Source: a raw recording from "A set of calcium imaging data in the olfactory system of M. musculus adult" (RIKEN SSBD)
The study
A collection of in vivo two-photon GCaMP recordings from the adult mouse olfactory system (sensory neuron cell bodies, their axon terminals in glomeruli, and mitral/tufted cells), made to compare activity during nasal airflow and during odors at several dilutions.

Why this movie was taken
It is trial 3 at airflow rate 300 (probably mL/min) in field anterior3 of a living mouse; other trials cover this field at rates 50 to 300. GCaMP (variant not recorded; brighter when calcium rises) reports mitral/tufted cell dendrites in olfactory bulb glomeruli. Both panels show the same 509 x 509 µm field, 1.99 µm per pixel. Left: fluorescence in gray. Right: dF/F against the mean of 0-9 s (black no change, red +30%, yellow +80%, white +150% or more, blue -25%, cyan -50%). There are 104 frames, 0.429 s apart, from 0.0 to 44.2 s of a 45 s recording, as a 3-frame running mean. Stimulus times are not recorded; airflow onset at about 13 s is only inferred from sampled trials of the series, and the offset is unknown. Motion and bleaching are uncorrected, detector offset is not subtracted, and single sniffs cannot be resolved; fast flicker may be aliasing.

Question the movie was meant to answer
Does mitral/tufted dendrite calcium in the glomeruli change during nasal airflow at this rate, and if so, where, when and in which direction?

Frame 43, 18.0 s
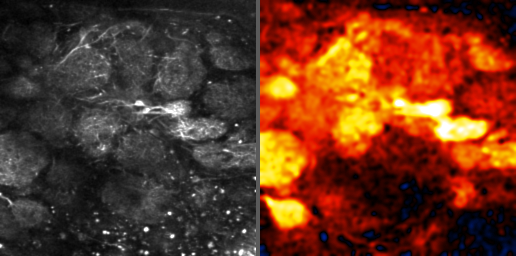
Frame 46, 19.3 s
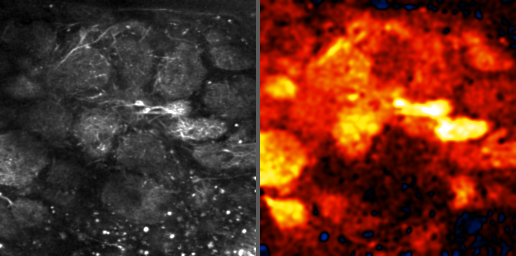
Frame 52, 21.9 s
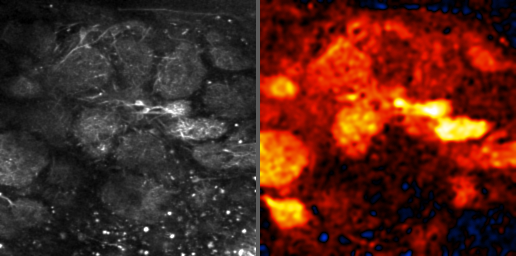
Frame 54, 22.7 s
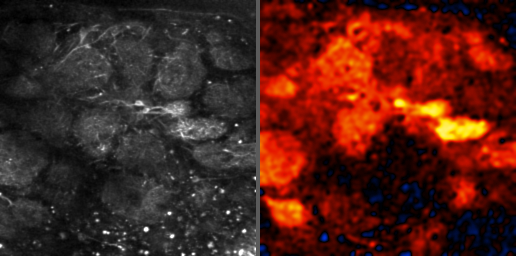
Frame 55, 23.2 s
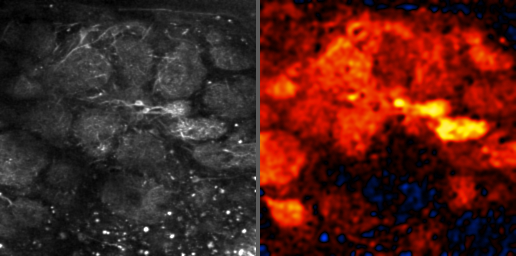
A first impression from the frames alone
Glomeruli under the same airflow differ sharply in how long calcium lasts, not only in amplitude. The glomerulus beside the central one rises to about 85% and is down to 24% by 16.3 s, while the small responder is still near 150% at 18 s and the weakly driven glomerulus beyond it keeps more than half of a small peak (notes; the contrast is obvious in the frames). Amplitude does not predict persistence, so saturation or one shared clearance rate cannot explain the ranking. Some glomeruli may signal flow onset and others ongoing flow. Unequal receptor adaptation, presynaptic inhibition or postsynaptic inhibition could each do this (inference).

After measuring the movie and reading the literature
Glomeruli differ repeatably in sustained response to airflow
When air is blown through a mouse's nose, the outlined olfactory bulb glomeruli light up at onset, but each then keeps its own repeatable fraction of that signal while the air flows; stronger responders mostly keep more, and the fraction shrinks to nothing at low flow.

What cannot be tested here comes first: there is no flow trace, no sensory-terminal imaging, no drug and no second animal. The cause is therefore open.

The observation is real. In this field of mitral/tufted dendrites the outlined glomeruli rise together at about 13 s and then part company. The one beside the central glomerulus falls to about a quarter of its peak by 16.3 s and a tenth by 18-22 s; the elongated one keeps half. In 18 glomeruli the fraction kept ranks the same in all three trials at this rate (rho 0.94-0.98), with between-glomerulus spread five times the trial scatter. It survives neuropil subtraction (rho 0.92-0.98). Three-frame averaging, display clipping and choice of window do not make it: normalising by response area gives 0.93-0.97. These are single-session data from one field.

Two of the reader's statements fail. The small responder is clipped in both panels; its unclipped pixels keep about 0.50, not 0.83. And amplitude does predict persistence, rho 0.80, about 63% of variance. The remainder repeats between trials (0.92-0.95; 0.76-0.94 after full neuropil subtraction), but only 4 of 153 pairs cross, larger peak with smaller tail, in every trial. A fixed contamination would also repeat, so this part is modest and its origin unproved.

The other rates help. The tail is graded by flow: larger at 300 than 200 in 18 of 18 glomeruli and at 200 than 100 in 18 of 18, though at 100 than 50 in only 13; at 50 none keeps more than 5%. The elongated glomerulus peaks alike at 50 and 300 but keeps 0.01 against 0.51. So persistence reflects ongoing drive, not slow clearance: at 50 every region halves within 1.7 s.

The onset peak changes less with flow, but not uniformly: at 50 it stays within 20% in 11 of 18, and the weak glomeruli shrink most (rho 0.81). Strong ones may be at a ceiling. The peak is also not ordered by rate (0.87 at 50, 0.77 at 100), which raises the possibility of a valve pressure spike or residual odor, a spike that a bee study vents away. If so, the ratio compares two stimuli. Tails below baseline in 13 of 18 at 50 suggest suppression or a small downward drift.

Different adaptation between glomeruli is known for odors. Iwata and colleagues, the inferred source, reported airflow responses differing in amplitude; I could not open it. In the searches made, I found no report of per-glomerulus sustained fraction under an airflow step in mice. It is a new case of a known kind.

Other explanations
1. Shared drive through one nonlinearity (GCaMP cooperativity, spike threshold, peak ceiling) makes weak glomeruli look transient. For: rho 0.80 with amplitude; strong glomeruli keep their peak as flow drops. Against: residuals repeat after amplitude and the peak-invariance index are removed. About 25% as the whole account, and certainly a large part of the ranking.
2. Onset peak is a delivery transient (pressure spike or odor left in the line); only the tail is flow. For: peak is not ordered by rate (0.87 at 50, 0.77 at 100); an air-pulse study vents its line to avoid such a spike. Not testable without a flow record. About 45% that it contributes; compatible with the best explanation, but the ratio would then compare two stimuli, not adaptation.
3. Neuropil, out-of-focus signal or local suppression. For: the most transient regions A, O, P cluster, and the tail is below baseline in 5 of 18 at both 100 and 50, and in 13 of 18 at 50. Against: trial ranking 0.92-0.95 at full subtraction. About 30% contribution.
4. Slow clearance specific to some glomeruli. Against: at 50 the peak halves in 0.9-1.7 s in all 19 regions, against 1.3-5.6 s at 300. After the tail ends it falls from 75 to 25% in 0.43-2.15 s in 16 of 18, with O and P having no usable tail; the longest fall is A, the most transient of the 16, opposite to what clearance predicts. Flow-off time is inferred from this same fall, so rate 50 is the independent evidence. About 5%.
5. Motion, bleaching, clipping: about 2% for the ranking; clipping does inflate C.

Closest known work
Nearest opened: PMC8474650 (passages): mitral/tufted output of different glomeruli adapts to odor to quite different degrees. Same kind of result; odor, not airflow. Left as new: the per-glomerulus sustained fraction under an airflow step, its trial repeatability and its flow dependence, in one field.
PMC8059884 (passages): glutamate input to mitral/tufted dendrites is adapting, facilitating or little changed depending on glomerulus, odor and concentration. Same diversity; odor and another sensor.
PMC8578712 (passages): GABA-B block changes gain, not inhalation-linked dynamics; glutamate receptor block reduces slower adaptation. Mechanism; odor only.
PMC8691435 (passages): honey bee antennal lobe responds tonically to air at two flow speeds. Same stimulus; insect.
PMC3027679 (passages): deodorized airflow alone gives respiration-related mitral/tufted firing in rat; spikes and field potentials, not glomeruli.
PMC13116878 (passages): stable glomerulus-specific basal activity depends partly on airflow; no flow-step kinetics in the passages read.
PMC4585128 (abstract only): habituation of glomerular odor responses reflects reduced peripheral input.

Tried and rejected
Color ratios for bright glomeruli (clipped). Baseline brightness as predictor (rho -0.17, p 0.50). Drift and outline placement. Clearance. The claim that amplitude does not predict persistence. My first statement that the onset peak is nearly independent of flow in general: narrowed, only 8 of 18 at rate 100 and 11 of 18 at 50 stay within 20%. A against I as a matched pair: unstable under neuropil subtraction. The display: 3-frame averaging flattens the peak equally in all glomeruli and area normalisation keeps the ranking. Residuals after a linear amplitude fit and full neuropil subtraction repeat less well (0.57-0.85). Rings contain real dendrites, so full subtraction is too strong and none too weak. Depth not testable (single plane).

